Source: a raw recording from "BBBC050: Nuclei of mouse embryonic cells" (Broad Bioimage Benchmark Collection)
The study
A nucleus segmentation benchmark of 3D fluorescence time-lapses of 15 live early mouse embryos, a set imaged from the fertilized egg towards the blastocyst. Eleven carry H2B-mRFP1 and four H2B-mCherry; "train" and "test" name these two sets, not treatments.

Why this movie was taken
It is one H2B-mRFP1 embryo of the set, not chosen for any event; no treatment or stimulus is recorded. Grey is histone H2B-mRFP1, which marks chromatin, including that of any polar bodies; cell outlines are not labelled. IX71 microscope, 20x oil lens. Each frame is a maximum projection of 51 planes 1.75 µm apart, so nuclei at different depths can overlap. Field 106 x 100 µm, 0.2 µm per pixel (0.8 µm raw, enlarged 4x). There are 11 frames, 8 h 20 min apart, from 0 to 83 h 20 min of imaging (times inferred from file names and the 10 min acquisition interval); time since fertilization is unknown. Whole divisions and movements can fall between frames, and single nuclei cannot be tracked reliably. Light smoothing, fixed contrast, gamma 0.55; the brightest spots clip. No registration or bleaching correction.

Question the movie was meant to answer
How do the number, size, position, shape and brightness of the labelled chromatin bodies compare from frame to frame in this embryo?

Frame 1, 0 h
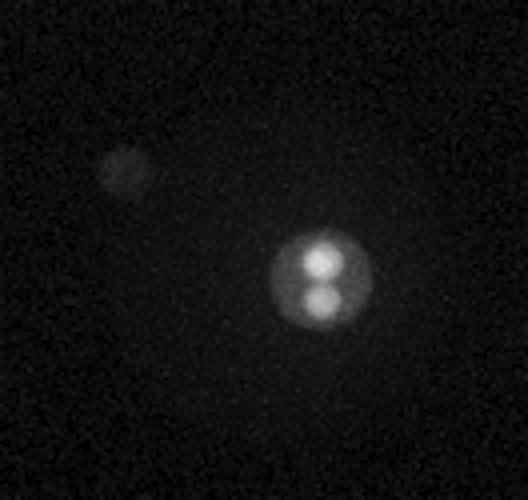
This is a live mouse embryo, normally a single cell about 80 µm across after fertilization. In such zygotes, egg and sperm chromatin form two pronuclei that replicate their DNA, move together and enter the first mitosis. Cleavage then divides the cytoplasm into ever smaller cells without growth, followed by compaction and the formation of a blastocyst of trophectoderm and inner cell mass. H2B-mRFP1 enters nucleosomes, so it reports chromatin, though unincorporated protein can also collect in nuclei. With no treatment, the series asks how the chromatin bodies multiply, shrink and rearrange over 83 h.

The embryo is probably at the one-cell, pronuclear stage. It shows one smooth, round compartment about 20 µm wide, suited to a swollen interphase pronucleus, holding two much brighter bodies of 7–8 µm. I would guess these are nucleolus precursor bodies, large in zygotes, with H2B-mRFP1 in or around them; compact chromatin is another possibility. Two pronuclei overlapping in depth could also project as this single outline. No mitotic figure is visible. The faint body of about 10 µm, roughly 45 µm away, is probably a polar body at the zygote's edge, although a weakly labelled nucleus cannot be excluded.

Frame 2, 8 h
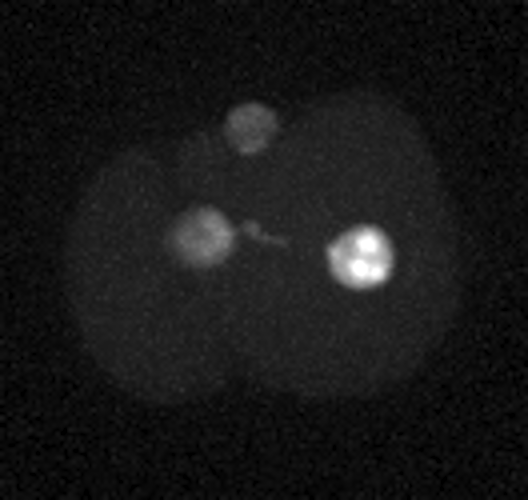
The embryo has most likely completed its first cleavage: faint cytoplasmic signal now outlines two blastomeres meeting at a cleft, each with one round interphase nucleus about 13 µm wide. This supports the one-cell reading at 0 h, although the mitosis itself fell between frames. Nuclear envelope breakdown would have released unincorporated H2B-mRFP1, and continued synthesis probably adds to the cytoplasmic haze. The roughly 10 µm body near the cleft is probably the polar body, now brighter.

Chromosome segregation was probably imperfect. A beaded thread extends from the dimmer nucleus toward its sister, in line with a small point on the brighter nucleus, which suggests a stretched or broken chromatin bridge; the bead may be a micronucleus. Such errors are known in cultured embryos. The brightness difference could reflect unequal chromatin or H2B loading, but the dimmer nucleus is also blurred, so depth may contribute. The brighter one holds three intense foci, possibly chromatin or H2B at nucleolus precursor bodies.

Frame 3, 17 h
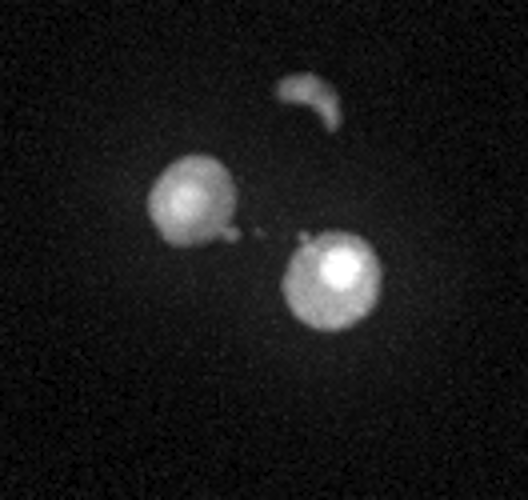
Both blastomeres remain in interphase at the two-cell stage, and their nuclei have swollen from about 13 µm to 18–20 µm across. That roughly threefold gain in volume fits continued nuclear import and chromatin decondensation. The cytoplasmic haze has faded while the dimmer nucleus has brightened, so free H2B-mRFP1 has probably moved into the nuclei. The two-cell stage of mouse typically lasts about 20 h, with DNA replication, a long G2 and the major wave of genome activation, though this marker reports none of these directly.

Each nucleus now shows one dominant bright body. In the brighter nucleus it replaces three foci, perhaps because nucleolus precursor bodies fused, although foci could overlap in projection. The nuclei are now closer in brightness, which weakens grossly unequal chromatin as the explanation.

The thread is gone, but facing buds and a faint speck between them suggest remnants of a broken bridge, possibly micronuclei. The probable polar body is now crescent-shaped, perhaps squeezed against the zona or degenerating.

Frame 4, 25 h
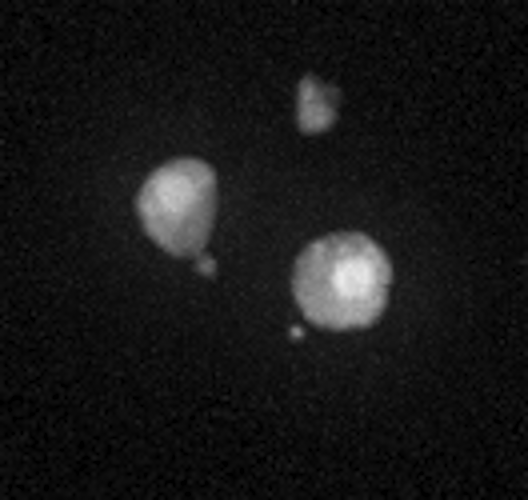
Both blastomeres are still in interphase, probably late in the long G2 of the two-cell stage. Two nuclei have now been present at three time points spanning about 17 h, and they have stopped swelling, at about 20 µm in their longest dimension. Both nuclei have begun to dim. In the rounder one the nucleoplasm has lost about a sixth of its signal while its large body remains roughly twice as bright as the nucleoplasm, so bleaching or a falling H2B-mRFP1 supply explains the change without H2B leaving the body. Because that body was clipped at 17 h, its own loss cannot be measured, and some release from a maturing nucleolus precursor body remains possible.

The other nucleus has become teardrop-shaped, tapering toward a body of 4–5 µm, as if a chromatin or envelope tether were pulling on it. A point of about 3 µm now lies just outside the rounder nucleus, on a different side from its earlier bud. If these are the same remnants, the bridge has been fully severed and they are probably micronuclei that moved or rotated with their nuclei. The central speck is no longer visible. The probable polar body has shifted from a crescent to a compact, uneven mass, consistent with turning or degeneration.

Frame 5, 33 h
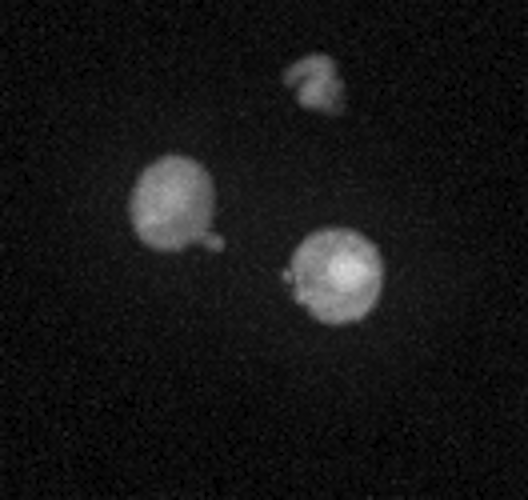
The embryo has not advanced beyond two cells, and its second cleavage now looks delayed or arrested. The same two-nucleus interphase arrangement appears in every sampled frame from 8 to 33 h, at least 25 h against the typical 20 h or so, with no condensed chromosomes. A checkpoint response to DNA damage from the suspected bridge could hold the cells, as could failed genome activation, culture stress or light exposure. The earlier "late G2" reading is therefore uncertain, because H2B does not reveal the cell-cycle phase.

The teardrop nucleus has rounded up but keeps its small body on a short stalk, which argues against sustained pulling and favours an attached bleb over a free micronucleus. A point of about 2 µm lies beside the other nucleus, now facing its sister, perhaps the earlier point moved by nuclear rotation.

Both nuclei have dimmed with little change in size, so bleaching or a falling H2B-mRFP1 supply is likelier than chromatin loss. The probable polar body is now hooked, consistent with degeneration or turning.

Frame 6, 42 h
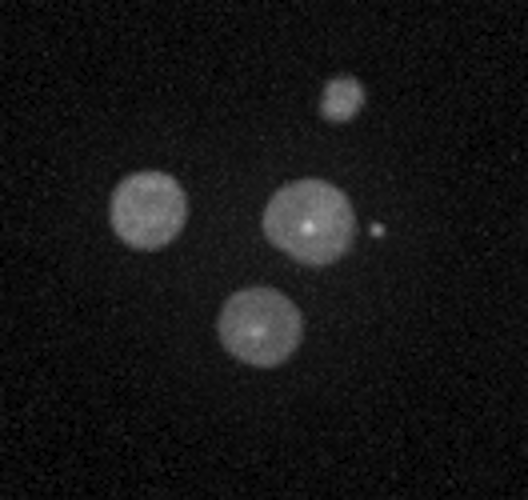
The embryo has resumed cleavage, so the arrest suggested at 33 h was at most a delay: at least one blastomere has divided, and three smooth interphase nuclei of about 15–18 µm replace the previous two. Mitosis and nuclear reassembly fell between frames. This could be a three-cell stage, with one blastomere lagging, or a four-cell stage with one nucleus hidden behind another. The largest nucleus has a shouldered outline, which could be two overlapping nuclei or one irregular nucleus.

The nuclei are mostly smaller and dimmer, as expected if chromatin and the H2B-mRFP1 pool were shared among daughters, with bleaching possibly adding to this. The broad bright body is gone, and two nuclei hold only small foci, perhaps reorganised chromatin around nucleoli.

The stalked bleb is no longer visible. A separate point of about 3 µm lies beside the largest nucleus, probably a micronucleus left from the earlier missegregation or newly formed. The probable polar body is compact and round again, about 9 µm across, which weakens progressive degeneration and favours turning or deformation.

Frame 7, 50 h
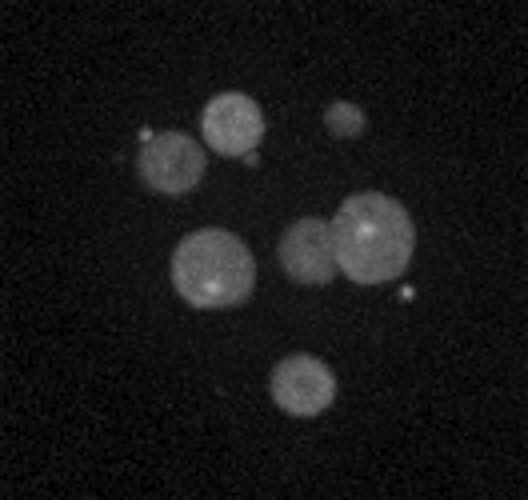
The embryo is now cleaving asynchronously from four toward eight cells: six smooth interphase nuclei are resolved, and no mitotic figure is visible. Four are about 13 µm wide, and two of 16–18 µm still carry a bright focus, as two nuclei did at 42 h. The simplest reading is that two of four blastomeres divided between frames, giving smaller nuclei in smaller cells, while two lag. This favours a hidden fourth nucleus at 42 h. However, a three-cell embryo in which every cell divided, the laggard yielding the two larger nuclei, would also give six.

The roughly 3 µm point remains beside the largest nucleus, which supports a persistent micronucleus in an undivided cell. Two further small bodies now sit beside two neighbouring small nuclei, perhaps sisters. They are probably micronuclei, suggesting new chromosome missegregation or inherited fragments that were previously hidden. The probable polar body is smaller and dimmer, from bleaching, depth or chromatin loss.

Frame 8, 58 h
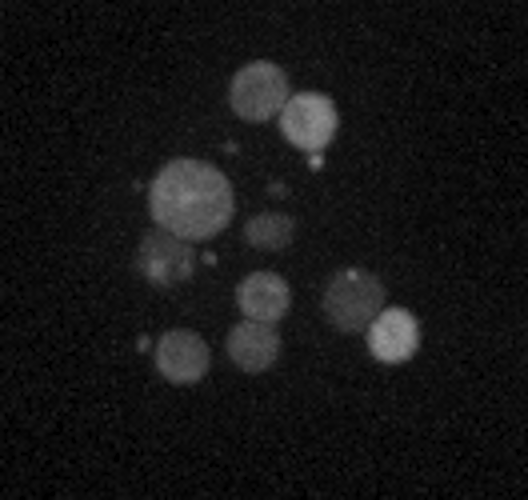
The embryo has kept cleaving unevenly, from six resolved nuclei to about nine in interphase, none an obvious mitotic figure. Eight are about 10–13 µm wide, and one of about 17 µm remains. At least three divisions must have fallen between frames, for example one of the two large laggards plus two smaller cells. The remaining large nucleus probably belongs to a blastomere still delayed, and extra DNA content could contribute. Cultured embryos starting at the pronuclear stage often reach 16 or more cells by now, so development looks slow.

Small chromatin bodies have multiplied from about three to at least four clear ones, plus fainter specks, and several lie close to nuclei. This supports continuing missegregation or micronuclear fragmentation. One dim nucleus is mottled with foci, perhaps from damaged or dying chromatin, although overlap or depth could mimic this. The faint oval body is probably the polar body, but could be a tenth, deep nucleus. The whole arrangement has changed, so embryo rotation probably accompanied division.

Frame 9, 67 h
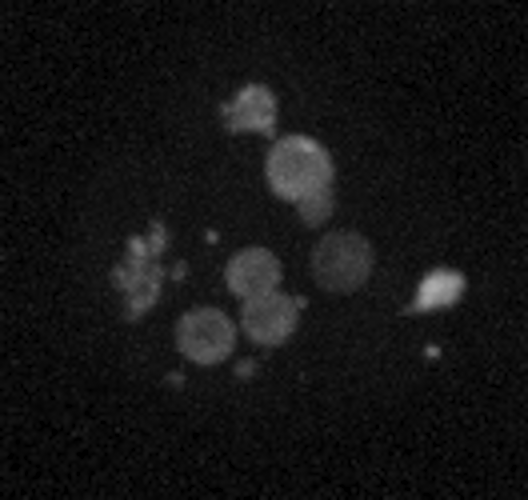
The embryo has added no resolved nuclei since 58 h, and some blastomeres are probably in mitosis, normal or faulty, or have fragmenting nuclei. Five smooth interphase nuclei of about 11–13 µm remain, one with a dimmer body at its edge (a deeper nucleus or the polar body), alongside three irregular chromatin masses.

The 17 µm nucleus is gone. A clumped mass about 19 µm long lies about 4 µm from where the mottled nucleus was and about 17 µm from where the large one was. Its projected signal is less than half that of the large nucleus but similar to the mottled one, so fragmentation of the mottled nucleus is perhaps the simpler source, though rotation prevents tracing. A second, lumpy mass has short projections, fitting prometaphase chromosomes; similar ragged figures, no brighter than interphase neighbours, occur in sibling embryos that go on to form blastocysts, so modest brightness does not argue against mitosis. The third is bright, compact and tapered, resembling either a shrunken, pyknotic nucleus or a metaphase plate with stray chromatin.

Mitosis is brief, so three coincident divisions would need synchrony or delay. A single frame cannot separate these from prolonged mitosis or death, and a lasting stall is not shown. About six small bodies persist, supporting accumulated chromosome damage.

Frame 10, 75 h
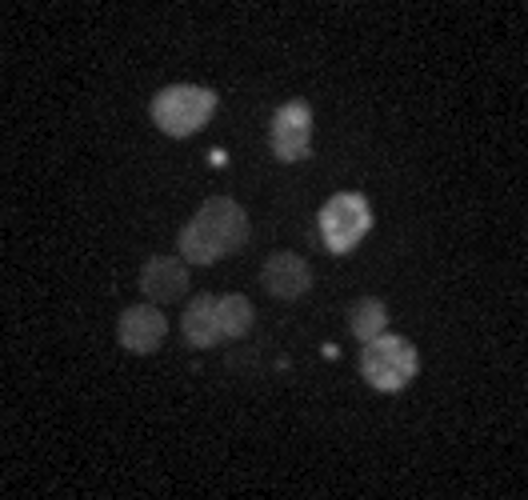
The embryo has resumed adding nuclei, with 11 or 12 now resolved. The clumped and lumpy masses of 67 h are gone, and mostly smooth or mottled interphase-like nuclei occupy the embryo instead. At least some of those masses were therefore probably mitotic chromosomes that segregated between frames, although which cells divided cannot be traced and some nuclei may have been hidden before.

The nuclei now fall into two groups. About seven are dim, smooth and roughly 10 µm wide, while four brighter ones lie around them. Unequal H2B-mRFP1 inheritance, chromatin compaction or depth could explain this. One bright nucleus has a dense rim and paler centre, fitting prophase, a prometaphase ring or early apoptotic chromatin margination; another is coarsely mottled. A third is elongated and irregular with one dense spot, so it could be a damaged nucleus rather than a healthy interphase one.

Two bright points of about 3 µm and fainter specks remain, probably micronuclei or fragments, so chromosome damage has not stopped division. The smaller body beside the mottled nucleus may be the polar body. The count is low for this age, and H2B alone shows neither compaction nor a cavity.

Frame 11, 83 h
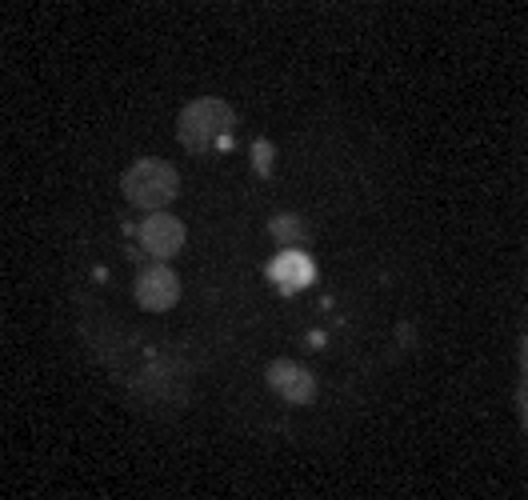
The embryo now seems to be losing nuclei rather than adding them. Only four smooth, round interphase nuclei of about 9–12 µm are clear, plus four smaller or irregular bodies, against 11 or 12 resolved nuclei at 75 h. Cell death probably accounts for part of the fall. However, diffuse haze near the other side of the embryo could be nuclei out of focus, so rotation or drift in depth may hide others.

The brightest chromatin body is dense, about 10 µm wide and knobbed at its edge, fitting pyknosis, although a mitotic chromosome mass is possible. If it is the rimmed nucleus of 75 h, shrinkage and brightening would favour apoptosis over the prophase I offered. A small tapered body, a bilobed one and at least five points suggest fragmentation or micronuclei.

The surviving nuclei form an arc beside a nucleus-poor space. That could be an early cavity, but lost or displaced cells explain it equally well, so a blastocyst is not shown.

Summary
A cleavage-stage mouse embryo replicates its chromatin and divides its cytoplasm without growing, so nuclei multiply while cells shrink. Here, one resolved pronucleus-like compartment at 0 h, perhaps two overlapping, had become two interphase nuclei by 8 h, with a thread suggesting a chromatin bridge. These swelled to about 20 µm by 17–25 h, probably through nuclear import and decondensation. Two nuclei were still present at 33 h, suggesting delay. Cleavage then resumed unevenly: three resolved nuclei at 42 h, six at 50 h and about nine at 58 h, while small, probably micronuclear bodies accumulated.

At 67 h five smooth nuclei accompanied three irregular masses. Recovery to 11 or 12 nuclei at 75 h suggests that some masses were mitotic. By 83 h only four smooth nuclei were clear, beside a dense, probably pyknotic body. Death probably contributed, though out-of-focus haze could hide nuclei. All mitoses fell between frames or remain uncertain, and neither compaction nor a blastocyst was demonstrated.

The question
The movie answers this partly. Resolved nuclei rose from one (0 h) to two (8–33 h), three (42 h), six (50 h), about nine (58 h) and 11 or 12 (75 h), with lower clear counts at 67 and 83 h. Nuclear width grew from 13 to about 20 µm between 8 and 25 h, then fell to 9–12 µm by 83 h. Shapes were mostly round, except for the 25 h teardrop and the 67 and 83 h irregular bodies. Positions rearranged repeatedly. Smooth nuclei brightened early and later dimmed, while a few compact bodies stayed bright. Overlap and depth limit counts, bleaching and clipping limit brightness, and sparse sampling prevents lineage tracing.

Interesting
1. The 8 h thread, the 25 h tethered body and later small bodies suggest that a first-cleavage bridge seeded micronuclei and perhaps delayed division. Missegregation is moderately likely; its causal role is a guess. Imaging at full 10 min resolution, lamin and γH2AX staining, and single-cell sequencing could test this.

2. H2B-mRFP1 filled two 7–8 µm bodies at 0 h, and the large bright bodies gave way to small foci by 42 h. Nucleolus precursor bodies may hold excess histone until they mature. I have low to moderate confidence, because compact chromatin would look similar. Nucleophosmin and DNA co-labelling, plus FRAP, would distinguish them.

3. Dim round nuclei coexist with bright compact bodies at 67 and 83 h. Selective death of damaged blastomeres is plausible, but unequal reporter inheritance or mitosis could contribute; my confidence is moderate at 83 h and low at 67 h. Membrane labelling, lineage tracking and a live caspase reporter, with phospho-H3 staining, would show whether micronucleated cells die preferentially.

